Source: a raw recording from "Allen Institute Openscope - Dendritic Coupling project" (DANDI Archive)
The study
Awake, head-fixed mice expressing GCaMP6f in layer 2/3 or layer 5 pyramidal neurons watch a screen, free to run on a wheel, while a two-photon mesoscope records two depths of visual cortex together. Mice are habituated to Gabor sequences and natural movies, whose patterns are violated in later sessions. The project asks whether coupling between apical dendrites and cell bodies depends on how well visual input matches predictions.

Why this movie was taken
It is one of many recordings, not chosen for its content, and has no pattern violations. Male mouse 631188 (Rbp4-Cre;Camk2a-tTA;Ai93, 144 days old), primary visual cortex, layer 5 pyramidal neurons; brightening reports calcium rises. Left: nominal depth 15 µm, aimed at apical dendrites. Right: 295 µm, aimed at cell bodies. A bright cell can ghost at the same spot in the other panel. Blank screen 0 to 9.9 s, then Gabor sequences to 44.4 s (four 0.3 s images, then 0.3 s blank, every 1.5 s). Mean running speed is 2 cm/s around 11 to 13 s, 2 to 10 cm/s around 29 to 40 s, otherwise about 0. Motion-corrected and denoised; three raw frames averaged per frame (about 0.28 s), so single images are barely resolved. Contrast is fixed, separate for each panel. Scale not recorded.

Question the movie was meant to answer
What activity, if any, appears in each plane during blank screen, Gabor sequences and running, and is it related between planes?

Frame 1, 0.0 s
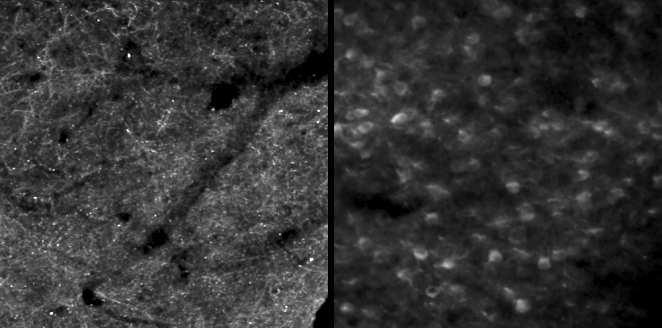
Layer 5 pyramidal neurons, the cortex's main output cells, are being sampled at two levels. Their cell bodies lie in the deep plane, and each sends an apical dendrite up to a branching tuft in layer 1, the target of the shallow plane. In other work, basal dendrites receive much of the local and feedforward input, while tufts receive feedback from higher areas. Back-propagating spikes and dendritic calcium spikes can link the two ends, and GCaMP6f reports the resulting calcium entry. The experiment probes how closely tuft and soma activity follow each other during blank screen, Gabor images and running.

The mouse is now still before a blank screen, so any activity would be spontaneous. In the shallow plane, fine branching processes and dense puncta form a neuropil, probably tuft branches and spines with some labelled axons, interrupted by unlabelled blood vessels. In the deep plane, scattered somata glow dimly, several as rings because GCaMP is largely excluded from the nucleus. A few are brighter, but one frame cannot separate raised calcium from stronger expression, so this is a baseline. No branch can be traced between planes, so parent cells of the tufts are unknown.

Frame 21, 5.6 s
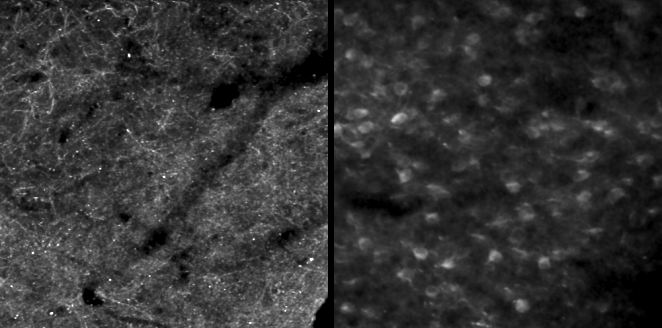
With the screen still blank and the mouse still, the layer 5 population is quiet but not silent: activity is sparse and appears mostly in individual cells rather than as a shared wave. One ring-shaped soma low in the deep plane, distinct at the start, fades into the background within about two seconds. This fits GCaMP6f decaying as calcium is cleared after a spontaneous burst, so its initial glow was probably activity rather than strong expression. Another soma, just above the dark vessel, begins to rise at 5.3 s and is clearly brighter in the current frame, probably the start of a new transient. The brightest soma stays nearly constant, which favours high expression or sustained calcium.

In the shallow plane, a short curved process in the fibre-rich corner lights up along its length at 5.3 s and is already fading by 5.6 s, while a few segments near the left edge begin to brighten. Vessel outlines hold steady, so brief dendritic or axonal calcium entry is likelier than a depth shift. It coincides roughly with the soma's rise, but a single coincidence with no traced link does not show coupling.

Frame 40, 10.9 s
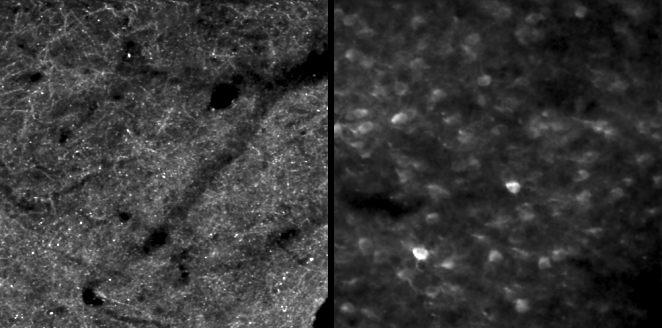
Layer 5 neurons start to fire strongly within half a second of the blank screen giving way to Gabor images, first one cell and then a second, while most neighbours stay quiet. The blank period keeps its own sparse activity: the soma above the vessel loses its glow, and at 7.0 s a soma at the top of the deep plane flashes together with a short branch at the top of the shallow plane. The branch lies far to one side of that soma, so it is not a ghost, but one coincidence proves little.

At 10.3 s, 0.4 s after image onset, a soma to the right of the vessel reaches its peak, probably from a burst of spikes opening voltage-gated calcium channels. It is already dimming at 10.9 s, when a second soma below the vessel becomes intense. Diffuse neuropil in both planes also climbs, by about 10% at 10.3 s, and scattered puncta brighten with it. The speed interval covering these events averages 0 cm/s, so the images are a likelier trigger than running, though one onset cannot exclude chance. Corner fibres and vessel outlines stay steady, so no depth shift is needed to explain the rise. It probably sums calcium in many dendrites and axons, but light leaking between planes could contribute to its being shared.

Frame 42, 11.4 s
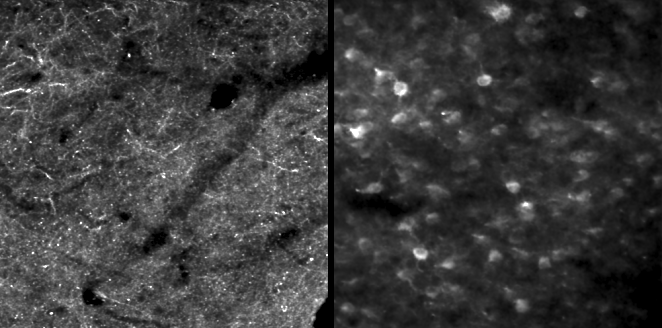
A wider set of layer 5 neurons is now recruited, in a staggered order rather than as one synchronous burst. A soma at the left edge of the deep plane and another at the top are bright by 11.2 s. A ring-shaped soma and its angular neighbour begin rising then and strengthen by 11.4 s, when a soma above the left part of the vessel also starts to rise. The soma right of the vessel, which led at 10.3 s, keeps fading, and the one below the vessel begins to dim, as calcium is cleared. Many neighbours stay dim.

Apical branches light up over the same half second: first short segments near vessels and the right edge, then long processes at the left edge. Diffuse neuropil peaks with them, about 25% above the blank level in the shallow plane. Vessel outlines hold steady and the segments are branch-shaped, so dendritic calcium entry is likelier than a depth shift or ghosting. Both compartments are therefore active together, through back-propagating spikes, local dendritic spikes or shared input, though no branch has a known parent soma. Running resumes at some point in this two-second speed interval and may raise excitability, as locomotion raises tuft activity in other V1 layer 5 work (PMC6974354), but recruitment had already begun and the first Gabor sequence is just ending too.

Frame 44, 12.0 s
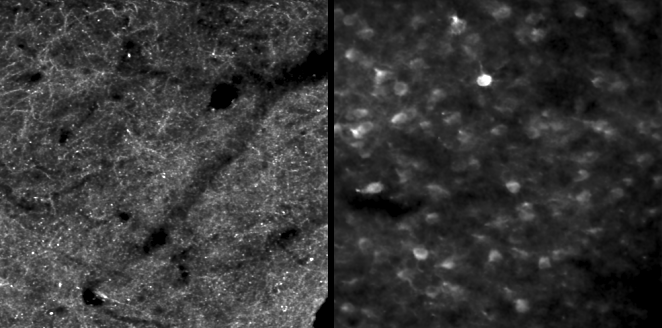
Activity passes to a different set of layer 5 neurons as the second Gabor sequence begins and running continues. The ring-shaped soma that peaked at 11.4 s falls to near baseline within 0.6 s, and the top and left-edge somata also dim, as expected when firing slows and calcium is cleared. Meanwhile a soma to its right climbs to the brightest in the plane, and the thin process leaving it brightens too, so calcium is rising in its proximal dendrite as well. A second cell near the top switches on, and the soma above the left part of the vessel strengthens. Successive images may drive differently tuned cells, but one pass cannot show this.

In the shallow plane, the active branches dim by 11.7 s and are nearly gone at 12.0 s, with vessels unchanged, which supports a brief dendritic calcium event. No comparable branch lights up with the newly active somata. Their tufts may lie outside this plane, or their spikes may not have invaded them strongly.

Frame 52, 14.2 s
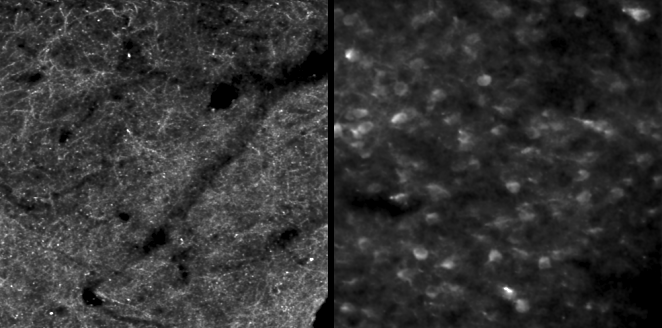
Layer 5 activity keeps passing between small groups of neurons, even after running largely stops near 13 s, so sustained running is not needed for it. The brightest soma of 12.0 s loses most of its glow by 12.8 s as calcium clears. A left-edge soma and one near mid-plane then brighten, followed at 13.4 s by a soma between them and another near the left edge. Corner somata lead at 14.0 s, and by 14.2 s a cell low in the plane is active. The third Gabor sequence began at 12.9 s, but image tuning remains a guess.

Thin apical branches flash at 13.4 s around the position directly above the central soma that peaks then, and both fade by 14.0 s. Their spread, branching shape argues against a simple ghost, making this the best candidate soma–tuft pair so far, perhaps linked by back-propagating spikes. Other somata are active too, so parentage is unproven. At 14.0 s, branches brighten briefly in both upper corners; the right-hand one overlies an active soma, so ghosting remains possible there.

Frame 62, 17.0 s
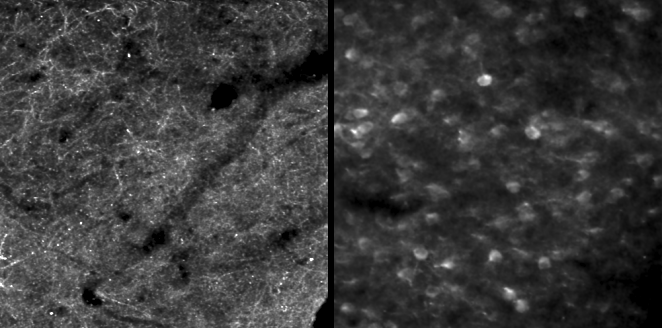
Layer 5 activity drops into a lull and then restarts in another small group of neurons while the mouse stands still, so running is not required for this recruitment either. Both upper-corner somata and the process at the vessel's edge dim by 14.8 s as calcium clears. Diffuse neuropil sinks to its blank-screen level near 14.4 s, swells by about 15% in both planes at 15.4 s, late in one Gabor sequence, and by about 20% at 17.0 s, late in the next. The images therefore probably engage the population even when few somata stand out. A left-edge soma flashes at 16.2 s and is already fading at 16.5 s, while the low cell dims and rebrightens, suggesting repeated bursts. By 17.0 s an upper-central soma, the brightest cell of 12.0 s, has switched on again with one to its lower right and another near the left edge. A thin process leaving it also brightens, consistent with calcium entry into a proximal dendrite.

Apical branches light up alongside them at 17.0 s, in the middle of the left half and at the lower left edge. The former include the thin segments that flashed with the central soma at 13.4 s, and that soma is rising again, which strengthens the pairing. Vessel outlines hold steady, and the lower-left-edge branches have no bright soma beneath. Shared input could still drive both compartments.

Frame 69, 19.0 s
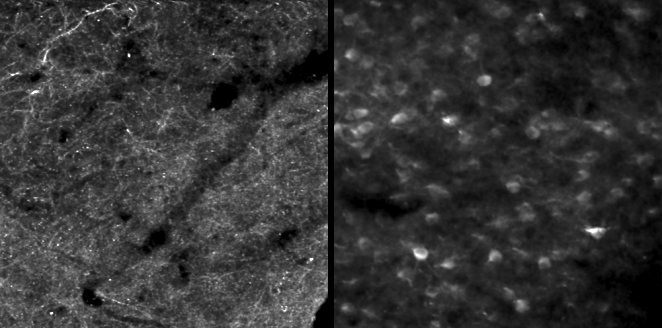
Layer 5 activity passes through one strong single-cell burst to a new group, while the mouse stays still. The upper-central soma and its lower-right neighbour peak at 17.3 s and then decay. The central soma and the thin segments around the position above it also peak at 17.3 s and fade together, the second time this cell and these branches have fired as a set, which favours back-propagating spikes reaching its tuft. A soma below the vessel, the same cell that burst at 10.9 s, climbs to the plane's brightest by 17.6 s, and thin processes leaving it, probably basal dendrites, show up with it, consistent with a burst invading them. No comparable apical branch lights up with it on either occasion, so its tuft may lie elsewhere or have been weakly invaded.

At 18.7 s a long apical branch and nearby segments at the upper left light up almost at once, together with a left-central soma and an angular one at lower right. Lighting along its whole length suggests a regenerative dendritic event or strong back-propagation. No bright soma lies directly beneath and the vessels hold still, which argues against ghosting and depth shift. Either soma, or one outside the field, could be the parent, so coupling stays unproven. By 19.0 s the branch is slightly dimmer.

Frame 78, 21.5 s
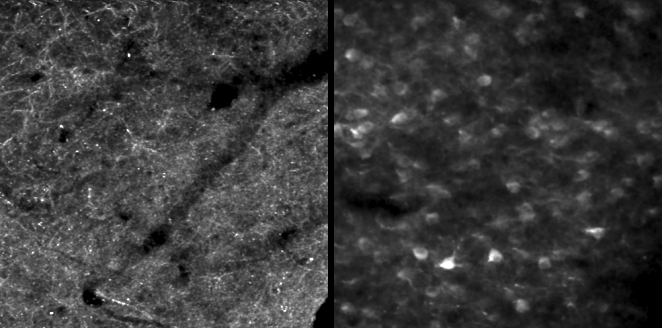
Layer 5 activity falls into another lull and then restarts in a small low-lying group, with the mouse still. The left-central soma fades by 19.5 s and the angular one dims in parallel, while the long apical branch is gone by 19.5 s, as expected when a brief calcium event is cleared. Few cells respond until 20.7 s although Gabor images continue, so individual neurons do not answer every sequence. Two low somata start rising at 21.2 s, late in the current sequence, as neuropil in both planes swells to about 20% above its blank level. By 21.5 s one soma is the brightest in the plane and the thin process above it brightens too, probably from a burst invading a dendrite. A left-edge soma also switches on.

The angular soma rebrightens at 21.5 s without the long branch, which weakens that pairing, although this second burst may be too weak to invade the tuft. Instead, a beaded process beside the lower-left vessel strengthens from 20.7 s, before these somata, and a row of puncta appears at 21.2 s. These could be dendritic segments or axonal boutons, with no identified parent.

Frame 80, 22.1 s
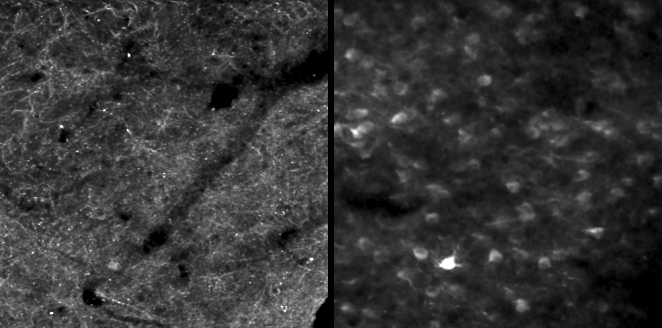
Layer 5 activity narrows to one dominant cell. The low soma that led at 21.5 s peaks at 21.8 s and has just begun to fall by 22.1 s, with short processes around it standing out, probably because a burst has invaded its dendrites. The beaded process above it dims faster than the cell body, as expected if a thin dendrite clears calcium more quickly. Its neighbour is already fading at 21.8 s and the angular soma by 22.1 s, so these cells share an onset but not a time course. The rise began late in one sequence and ended in the short blank that follows, so with GCaMP6f's lag it may still reflect the last images.

In the shallow plane, the row of puncta and the left-edge segments fade by 21.8 s, suggesting brief local calcium entry. A blurred, soma-sized patch exactly above the brightest soma rises and falls with it; this is almost certainly a ghost, not tuft activity. A few small spots at the upper left, one beside a small vessel, also follow the soma's rise and decline but lie far from the ghost's position. They could be tuft branches cut in cross-section or axonal boutons, so a distant link is possible, though no long branch lights up with this strong burst.

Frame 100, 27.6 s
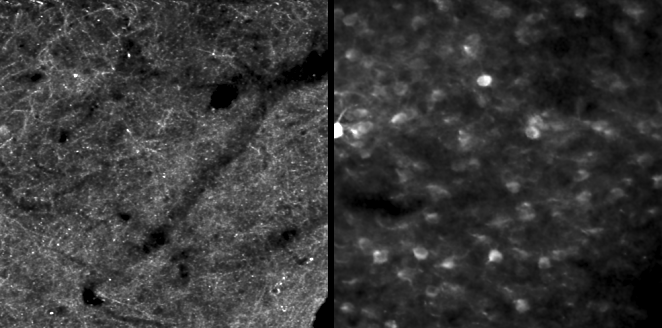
Layer 5 activity returns to brief, mostly single-cell bursts and then recruits a new group, with the mouse still. The dominant low soma dims steeply by 22.9 s but keeps a weaker glow until about 24.9 s, consistent with calcium clearing slowly after a large burst. Its patch in the shallow plane disappears by 22.9 s, supporting the ghost reading. An upper-left soma flashes at 22.9 s and is nearly back to baseline by 24.0 s. After a lull at 24.9 s, an elongated low cell or proximal dendrite brightens at 25.4 s, then its neighbour peaks at 26.0 s. By 27.6 s a left-edge soma is intense and the upper-central one fires its third burst after 12.0 and 17.3 s; the process leaving the former also brightens, probably from a burst invading its dendrite. Neuropil swells modestly at 24.3, 26.0 and 27.6 s, each time near the end of a Gabor sequence, so image timing probably paces the population even though different cells lead.

In the shallow plane, a thin process near the lower right edge lights up at 24.0 s without an obvious partner soma, perhaps local dendritic or axonal calcium entry. The left-edge patch at 27.6 s matches the bright soma's position and is probably a ghost, but a small bright spot at the upper left has no bright soma beneath it.

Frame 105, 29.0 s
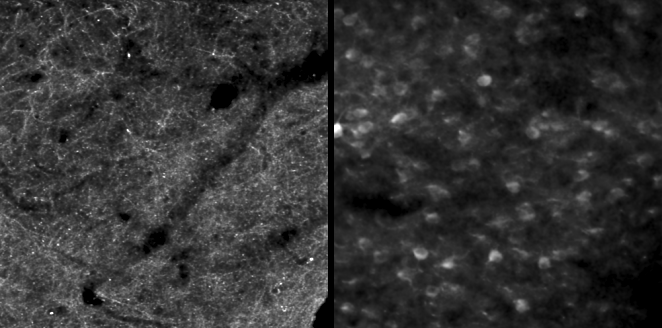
Layer 5 activity enters another lull as the group active at 27.6 s winds down, probably because spiking slows and calcium is pumped out faster than it enters. The low left soma is near baseline by 28.2 s, and a bright spot on an upper cell, still strong at 27.9 s, drops just as quickly. The upper-central soma declines more gradually and stays visible at 29.0 s. The process leaving the left-edge soma fades from 28.2 s and is almost gone by 29.0 s, while the soma still glows. A thin process can clear calcium faster than a cell body, though the soma's signal is too bright for the display to show its early decline.

No new strong burst appears, although a Gabor sequence runs from 27.9 s, and this time neuropil in both planes also sinks to near its blank-screen level instead of swelling late in the sequence. The images therefore do not engage the population equally on every pass.

In the shallow plane, the left-edge patch weakens with its soma, supporting the ghost reading. The small upper-left spot also disappears, consistent with brief calcium entry in a dendrite or axon of unknown origin.

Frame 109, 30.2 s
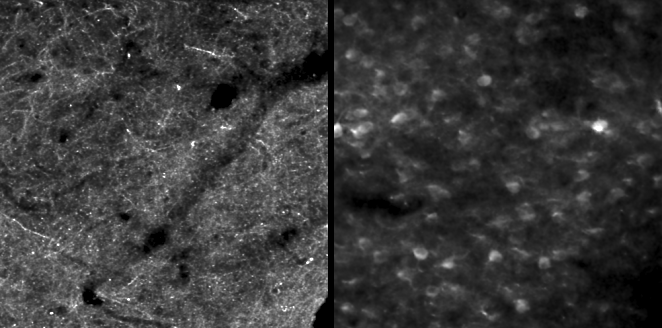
Layer 5 activity restarts in both compartments about half a second into a Gabor sequence, in the two-second interval in which running resumes. The lull holds through 29.6 s while the left-edge soma keeps dimming. A soma in the right half of the deep plane then begins to rise at 29.9 s and is intense by 30.2 s, probably from a burst adding calcium faster than it is cleared. A process or cell at the right edge rises with it, and a soma near the left edge brightens at 30.2 s; most neighbours stay unchanged.

Apical branches light up at 30.2 s in several separate places: near the round upper vessel, at the top, at the left edge and beside the lower-left vessel, with scattered puncta. Several near the round vessel, beside the oblique vessel and at the top start at 29.9 s and follow the right-hand soma frame by frame, making it a candidate parent, though many branches light at once. Vessel outlines hold steady and no bright somata lie directly beneath, arguing against depth shift and ghosting. The broad dendritic recruitment resembles that at 11.4 s, so locomotion-related excitability or feedback may contribute, but the running onset is known only to about two seconds, an image sequence is under way, and earlier branches lit without running.

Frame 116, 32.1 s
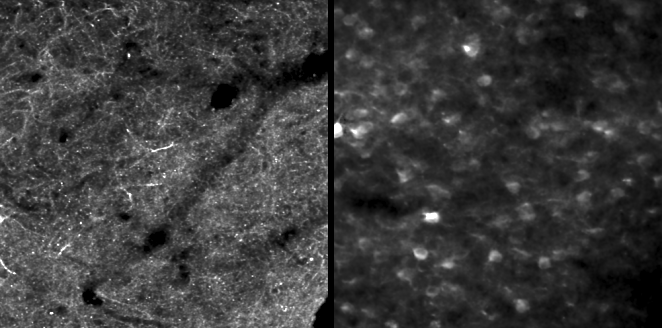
Both compartments now stay active as running continues, but through successive brief events in different cells and branches rather than one sustained rise. Apical recruitment peaks at 30.4 s, when a long branch at the lower left edge and segments beside several vessels and at the right edge light up nearly together; most are fading by 30.7 s. The right-hand soma is already dimming at 30.4 s.

A second set follows at 31.3 s: the soma above the vessel that flashed at 5.6 s and one at the right brighten while a forked process lights beside the oblique vessel. The left-central soma of 18.7 s also fires at 31.3 to 31.6 s, but with left-edge processes rather than the long upper-left branch, which weakens that earlier pairing. The left-edge soma, dimming earlier, jumps by 31.8 s, probably from a new burst. By 32.1 s a compact soma just below the vessel's right end, not the ring-shaped cell farther down, and an upper soma switch on sharply, with fresh branches mid-left and at the lower left edge. Some lie near the position above the compact soma without matching its shape, making a tuft link possible but unproven. Running-related excitability may favour this faster turnover, though Gabor images continue too.

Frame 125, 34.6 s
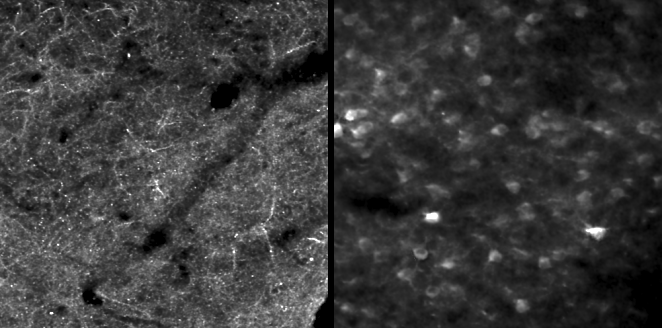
Several layer 5 neurons now refire together with their own sets of apical branches, the strongest evidence so far for soma–tuft coupling. The compact soma below the vessel is bright with mid-left and lower-left segments at 32.1 to 32.4 s; all weaken by 33.2 s and surge again at 33.8 s. The branches' thin, scattered shapes argue against ghosting, unlike a soma-sized patch directly above the cell, which is probably a ghost. Back-propagating bursts into one tuft are likely, perhaps with dendritic calcium spikes, though shared input remains possible. Both bursts fall near the end of a Gabor sequence, but two repeats cannot show tuning.

Between them, at 33.0 s, the top soma of 7.0 s fires again as the same short top branch lights up with it, so this pairing holds in the still mouse before a blank screen and in the running mouse viewing images. The central soma also flashes, with the thin segments that accompanied it at 13.4 and 17.3 s. By 34.6 s the angular lower-right soma is intense and its short processes show, while a forked branch lights directly above and another toward the right edge; these stayed dark when it burst at 18.7 and 21.8 s. A left-edge soma fires at the same moment, so parentage is uncertain. Running continues and is fastest here, so heightened excitability may contribute.

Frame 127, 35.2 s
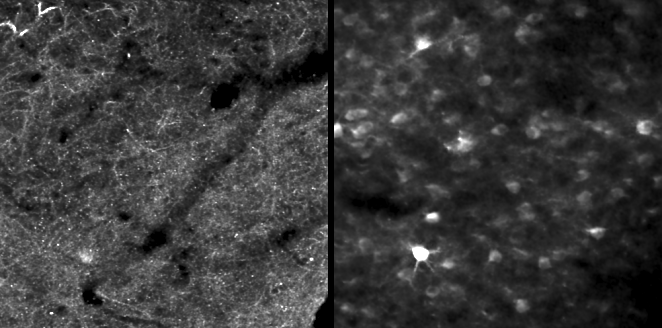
Layer 5 activity shifts to cells that have mostly fired before, as running continues and a Gabor sequence ends. Below the vessel, the ring-shaped soma of 10.9 and 17.6 s rises at 34.9 s and is the plane's brightest by 35.2 s, with several basal dendrites standing out, probably because a burst of spikes has invaded them. The blurred, soma-sized patch directly above it in the shallow plane is almost certainly a ghost, and for the third time no branch lights up clearly with this cell, so its tuft probably lies elsewhere or is weakly invaded.

An upper soma and its process start rising at 34.9 s and are intense by 35.2 s, while thick branches in the upper-left corner follow the same course. They lie to one side of the soma, so a laterally spreading tuft is plausible but unproven. The central soma and a right-edge soma switch on at 34.9 s. Around the position above the former, the same thin segments that lit with it at 13.4, 17.3 and 33.0 s brighten again and begin to fade by 35.2 s. Four matching coincidences, two still and two running, make this the best-supported soma–tuft pair here.

The forked branch is gone by 34.9 s as the lower-right soma begins dimming, which modestly supports that pairing.

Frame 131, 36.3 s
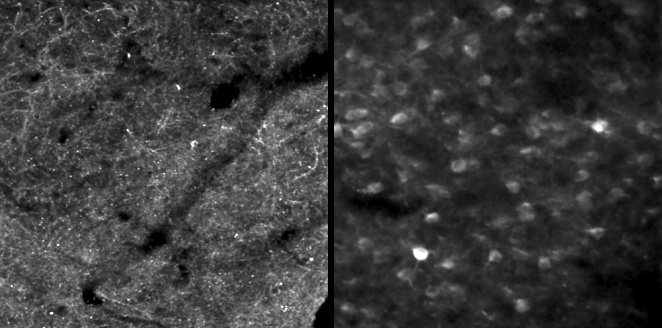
The layer 5 population hands over again as running slows from about 10 to 3 cm/s and a new Gabor sequence starts at about 35.4 s. The central soma drops by 35.5 s and the upper soma declines more gradually to near baseline. The upper-left corner branches dim sharply from 35.5 s and are almost gone by 36.3 s. Their shared onset and faster decay modestly support that pairing, since thin dendrites can clear calcium faster than a cell body. The ring-shaped soma stays too bright for the display, but its basal dendrites and its ghost fade, so its calcium is probably falling.

New events follow one another. Apical segments at the top, others in mid-plane and a small upper soma brighten at 35.7 s. The right-hand soma of 30.2 s rises at 36.0 s and is intense by 36.3 s. The spots and segments near the round vessel and beside the oblique vessel that lit with it at 30.2 s relight in step, away from its ghost position, so this repeated constellation probably belongs to its tuft. The top branch that lit at 30.2 s stays dark, so it belongs to another cell or was not invaded this time. At 36.3 s a long curved branch near the right edge also lights up; its parent is unknown.

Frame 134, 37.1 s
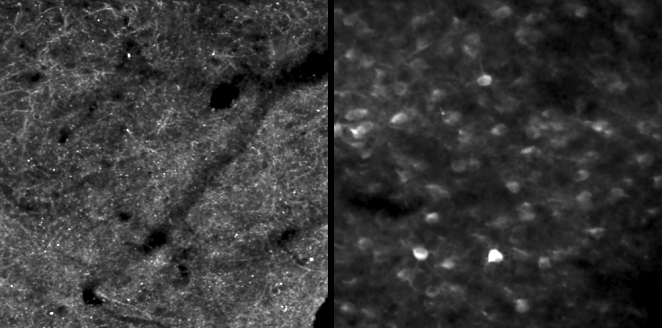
Layer 5 activity splits between the compartments: apical branches go quiet while somata burst, as the mouse keeps running slowly. The right-hand soma drops steeply by 36.6 s as calcium clears, and its repeated constellation of segments fades with it, which supports that candidate pair. The long curved branch near the right edge is still visible at 36.6 s and gone by 36.9 s, so it may follow a different cell or have taken in more calcium.

Below the vessel, the soma that burst at 26.0 s starts rising at 36.6 s, at the end of a Gabor sequence, and stays intense through the short blank to 37.1 s; a faint patch directly above it is probably a ghost. An elongated central cell only flashes at 36.6 s, while the ring-shaped soma now visibly dims. By 37.1 s the upper-central soma that fired at 12.0, 17.3 and 27.6 s brightens again with the thin process above it, and so does a left-edge soma.

No comparable apical branch lights up with these bursts, as on their earlier firings. Their tufts may lie outside this plane or be weakly invaded, so running alone does not guarantee detectable tuft calcium.

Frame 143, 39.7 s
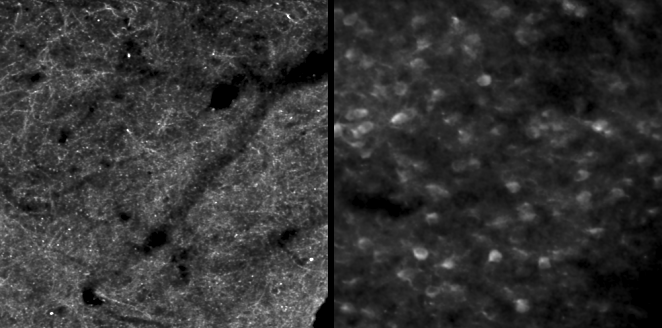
Layer 5 activity winds down through brief single-cell bursts that overlap less and less, as the mouse runs at about 3 cm/s, well below its peak near 34 s, and Gabor sequences continue. The upper-central soma and the left-edge soma peak at 37.4 s and decay by 38.5 s, and the process above the former fades too. The soma below the vessel dims over the same period, as expected when bursts stop and calcium is cleared. A ring-shaped soma right of centre flashes at 38.0 s and is near baseline by 38.5 s, and the angular lower-right soma brightens weakly at 38.3 s without the fork that lit with it at 34.6 s. The right-hand soma of 30.2 and 36.3 s rises at 38.8 s, peaks with a weaker neighbour at 39.1 s and has largely decayed by 39.7 s.

Apical branches stay mostly quiet. Two spots of the right-hand soma's constellation relight faintly at 39.1 s although its burst looks as bright as before, so its tuft may be invaded less this time. A short process near the top right lights up at 39.4 s and is still bright at 39.7 s, when somata at the top of the deep plane brighten modestly, but they do not lie directly beneath it, so a link is only a guess. Activity falls as running slows, so locomotion may add to it, yet neither slow running nor images sustain branch activity.

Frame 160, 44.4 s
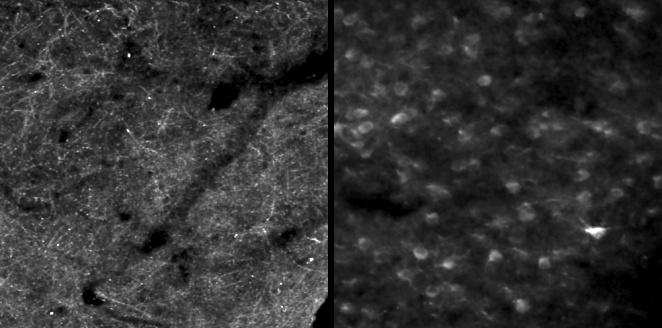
Layer 5 activity falls into a long lull once running stops, then ends with one strong burst that coincides with apical activity. The right-hand and top somata fade from 40.5 s as calcium clears, and so does the short process near the top right. Neuropil stays only slightly above its blank-screen level in the shallow plane and near it in the deep plane, with one modest swell at 41.1 s. An upper-left apical spot flashes at 40.8 s without a bright soma beneath, and a small low cell or proximal dendrite flashes at 41.3 s and is nearly gone by 41.9 s. Gabor sequences continue throughout, so the images recruit few cells in this state.

A right-edge soma flashes at 43.9 s, and by 44.4 s, as the last sequence ends, the angular lower-right soma, dim at 43.6 s, is intense. Thin processes leaving it brighten too, probably because a burst of spikes has invaded its dendrites. The upper part of the fork that lit above it at 34.6 s shows again, with the branch toward the right edge, while other segments lit then stay dim. Repeating the same shapes argues against a ghost, strengthens this candidate pair and shows that the coincidence does not require running. Yet bursts of similar brightness at 18.7 and 21.8 s left these branches dark, so the tuft does not follow every somatic burst. Back-propagation or shared input could explain the coincidence, but parentage is unproven.

